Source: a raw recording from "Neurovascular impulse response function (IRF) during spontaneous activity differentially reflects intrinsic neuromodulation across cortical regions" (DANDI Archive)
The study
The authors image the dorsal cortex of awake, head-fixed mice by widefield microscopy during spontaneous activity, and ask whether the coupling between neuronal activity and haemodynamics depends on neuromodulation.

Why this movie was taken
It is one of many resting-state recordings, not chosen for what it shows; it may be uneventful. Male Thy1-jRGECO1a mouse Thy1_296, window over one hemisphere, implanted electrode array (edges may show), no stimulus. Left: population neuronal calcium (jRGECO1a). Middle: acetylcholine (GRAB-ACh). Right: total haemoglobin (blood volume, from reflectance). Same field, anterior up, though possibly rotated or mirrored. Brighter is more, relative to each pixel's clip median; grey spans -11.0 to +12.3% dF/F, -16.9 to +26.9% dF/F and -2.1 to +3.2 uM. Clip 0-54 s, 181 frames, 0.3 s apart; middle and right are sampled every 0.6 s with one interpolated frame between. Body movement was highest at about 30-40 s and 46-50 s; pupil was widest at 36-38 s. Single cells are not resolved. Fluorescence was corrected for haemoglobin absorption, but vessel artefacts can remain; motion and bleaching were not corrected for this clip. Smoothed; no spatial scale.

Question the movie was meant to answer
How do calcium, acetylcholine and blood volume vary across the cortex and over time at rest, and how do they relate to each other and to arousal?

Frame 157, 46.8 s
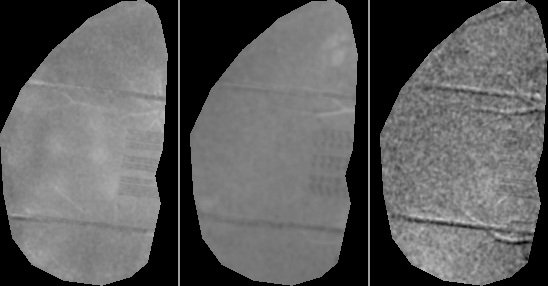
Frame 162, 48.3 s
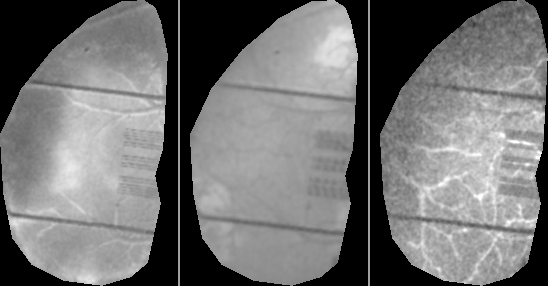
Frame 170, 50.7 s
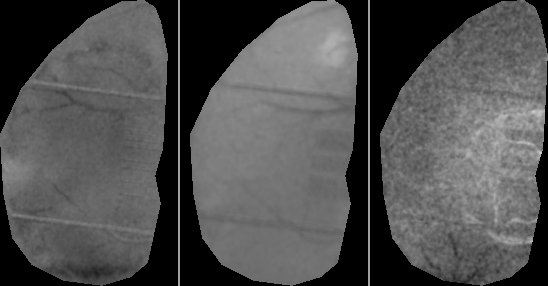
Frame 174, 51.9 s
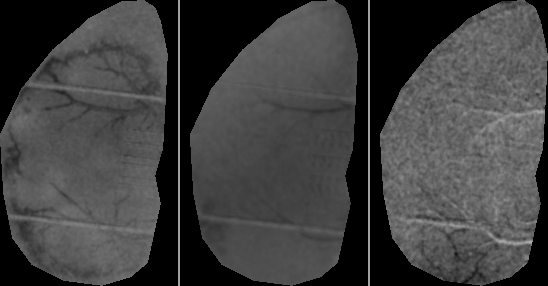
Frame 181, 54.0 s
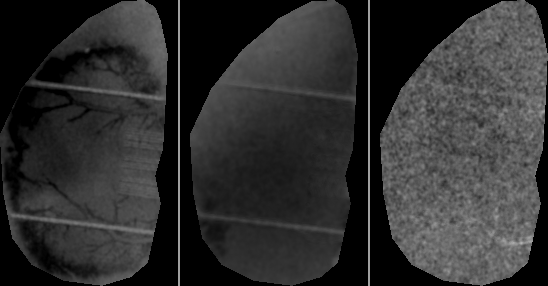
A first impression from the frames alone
Posterior arteries lose blood below their median just after a local calcium drop, while the rest of the cortex sits near or above its median. Seen: at 50.7 s posterior calcium is low, and the haemoglobin map behind the posterior strip is dark with thin dark branches, while medial cortex and its trunk arteries still hold extra blood. At 51.9 and 52.2 s the dark branches persist while most of the field is near median. They appear to lie on, or close to, branches that were filled at 48.3-49.2 s, and they were also dark at the general blood low of 12.3 s. Inference: this may be focal arteriolar constriction below baseline after a local neuronal silence, which would be a regionally restricted negative neurovascular response while acetylcholine is still above median. The notes treated the posterior calcium loss as partly vessel residue and did not follow the arterial undershoot. If the haemoglobin came first, residual absorption or local supply could explain the calcium drop instead.

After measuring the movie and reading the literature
Back-of-cortex vessels dip after local nerve quieting
In one event in one mouse, neurons at the back of the cortex went quiet as a movement bout ended, and the vessels there held less blood than usual within about a second while the middle of the cortex still held extra, roughly as the ordinary link between nerve activity and blood volume predicts.

First, what could not be tested: artery identity in raw reflectance, vessel diameter, noradrenaline, oxy/deoxy haemoglobin and a whole-recording baseline. 'Constriction below baseline' is therefore unproven.

What was seen is real: one event in one mouse. Between 50.4 and 52.2 s branches behind the posterior strip lose blood volume below their clip median while medial cortex is at or above its own. They are the branches that filled earlier (r = -0.53 and -0.54); the same map displaced sideways gives about zero. Implant edges are quiet in three of four sampled frames. Clip-median subtraction decides the sign, but cannot create a 3.2 uM loss along the same branches.

Calcium between the vessels steps from +0.8 to -5.0% at 50.1 s, against about -2 points medially, equally on and off arteries. Artery haemoglobin is lowest, -0.80 uM, at 51.6 s. The steepest blood loss, however, comes before this step. Acetylcholine is raised only at the start.

A special negative response is probably not needed. A kernel fitted on this mouse's other recording predicts -0.64 and -0.69 uM where -0.75 and -0.80 were seen, with whole-clip r 0.73 against a shifted maximum of 0.43. In 5 of 5 calcium movies, 4 mice, the posterior-minus-middle blood difference follows the calcium difference by 1.2 s.

Several results cut against a strictly local account. Four of 17 clear artery troughs occurred with posterior calcium above median. Depth does not scale with the calcium drop in 24 troughs. Medial calcium predicts the posterior arteries equally well over the clip, and prediction errors are as large as the dip. A kernel fitted within the clip over-predicts it. In one other mouse middle cortex is almost uncoupled, and in another posterior blood volume correlates as strongly leading as lagging.

Repetition is partial. In the same mouse's other movie the same arteries invert after a posterior calcium fall, but medial cortex falls too, and the only frame with the regional split has high posterior calcium. The full pattern is thus one event in two recordings. Medial cortex keeping extra blood also reverses there.

The nearest paper opened, PMC11177117, reports a post-stimulus undershoot with the same signals; PMC4933561 shows dilation then constriction in diameters. What is left is one spontaneous, regional example. Shown: the dip, its place, its approximate agreement with linear coupling. Untested: cause and mechanism.

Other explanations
(a) Active constriction beyond linear coupling: about 10%. For: deepest artery-minus-tissue contrast in the clip. Against: the independent kernel already gives most of the dip; -0.58 contrast slope recurs in the other movie. Diameter and noradrenaline untested.
(b) Global arousal or movement-linked oscillation, not local activity: about 18%. For: posterior HbT dips repeatedly, medial calcium predicts the posterior arteries as well over the clip, no scaling with local drop, 4 of 17 troughs with calcium above median. Against: no fixed posterior lead (lag about 0.1 s), and the regional difference follows the regional calcium difference in 5 of 5 movies.
(c) Haemoglobin first, with residual absorption or supply making the calcium drop: about 5%. For: steepest HbT loss precedes the calcium step. Against: calcium falls equally on and off arteries in one frame; less blood should brighten uncorrected fluorescence (inference).
(d) Displacement, veins or edges: about 2%. Against: shift null, strip control, overlap with filled branches, no match to the tree in the calcium panel (r -0.03). Vein identity was not excluded in raw reflectance.
(e) Medial cortex as the outlier: its HbT (1.34, 1.11, 0.42) exceeds prediction (0.66, 0.08, -0.17 uM). This fails to repeat: at 10.8-12.0 s in the other movie medial HbT is -0.23, -0.77, -0.87 against +0.02, +0.08, +0.18 predicted, the opposite direction.

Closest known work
NEAREST OPENED: PMC11177117: widefield jRGECO1a, GRAB-ACh and HbT in awake head-fixed mice; the air-puff haemodynamic response shows a 'broad peak and poststimulus undershoot'. Same signals and kind of undershoot. Left as new here: one spontaneous, regional example seen along individual branches.
- PMC4933561 (opened): dilation then constriction in about half of two-photon measurements after sensory stimulation; interneuron activation reproduces it, through neuropeptide Y-Y1. Stimulus-driven, true diameters.
- PMC10592480 (opened): spontaneous HbT in awake jRGECO1a mice consistent with convolution of neural activity; regional consistency not fully evaluated; no arterial dip in the passages read.
- PMC4748280 (opened): negative optical response with reduced flow and decreased (mixed with increased) neuronal activity in cat visual cortex; electrical stimulation.
- PMC13138759 (opened): model of post-activation arteriolar constriction and undershoot.
- PMC7758068 (opened): matches only in references.
- PMC2680207, Devor 2007, 'Suppressed neuronal activity and concurrent arteriolar vasoconstriction...': seen in reference lists, could not be opened; a lead only.

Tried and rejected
Calcium-panel vessel tree as source of the dark branches: r -0.03. Motion: quiet strip in 3 of 4 sampled frames. Vessel residue as cause of the calcium drop: equal on and off arteries. Fixed posterior lead: lag about 0.1 s. Scaling with local calcium drop: none, 24 troughs. Medial retention as a general rule: reversed in the other recording. Within-clip kernel over-predicts the dip.
PROCESSING: per-pixel median subtraction over 54 s sets what counts as 'below'; an inverted tree means only that arteries fell further below their own medians than tissue did. A different excerpt could change the sign or contrast, but could not create the 3.2 uM artery loss in 2.4 s or its place on the filled branches. Interpolation blurs timing to about 0.6 s; display clipping (-2.1 to +3.2 uM) may trim the artery peak, not the dip; smoothing and widefield summing over depth mix artery and tissue.

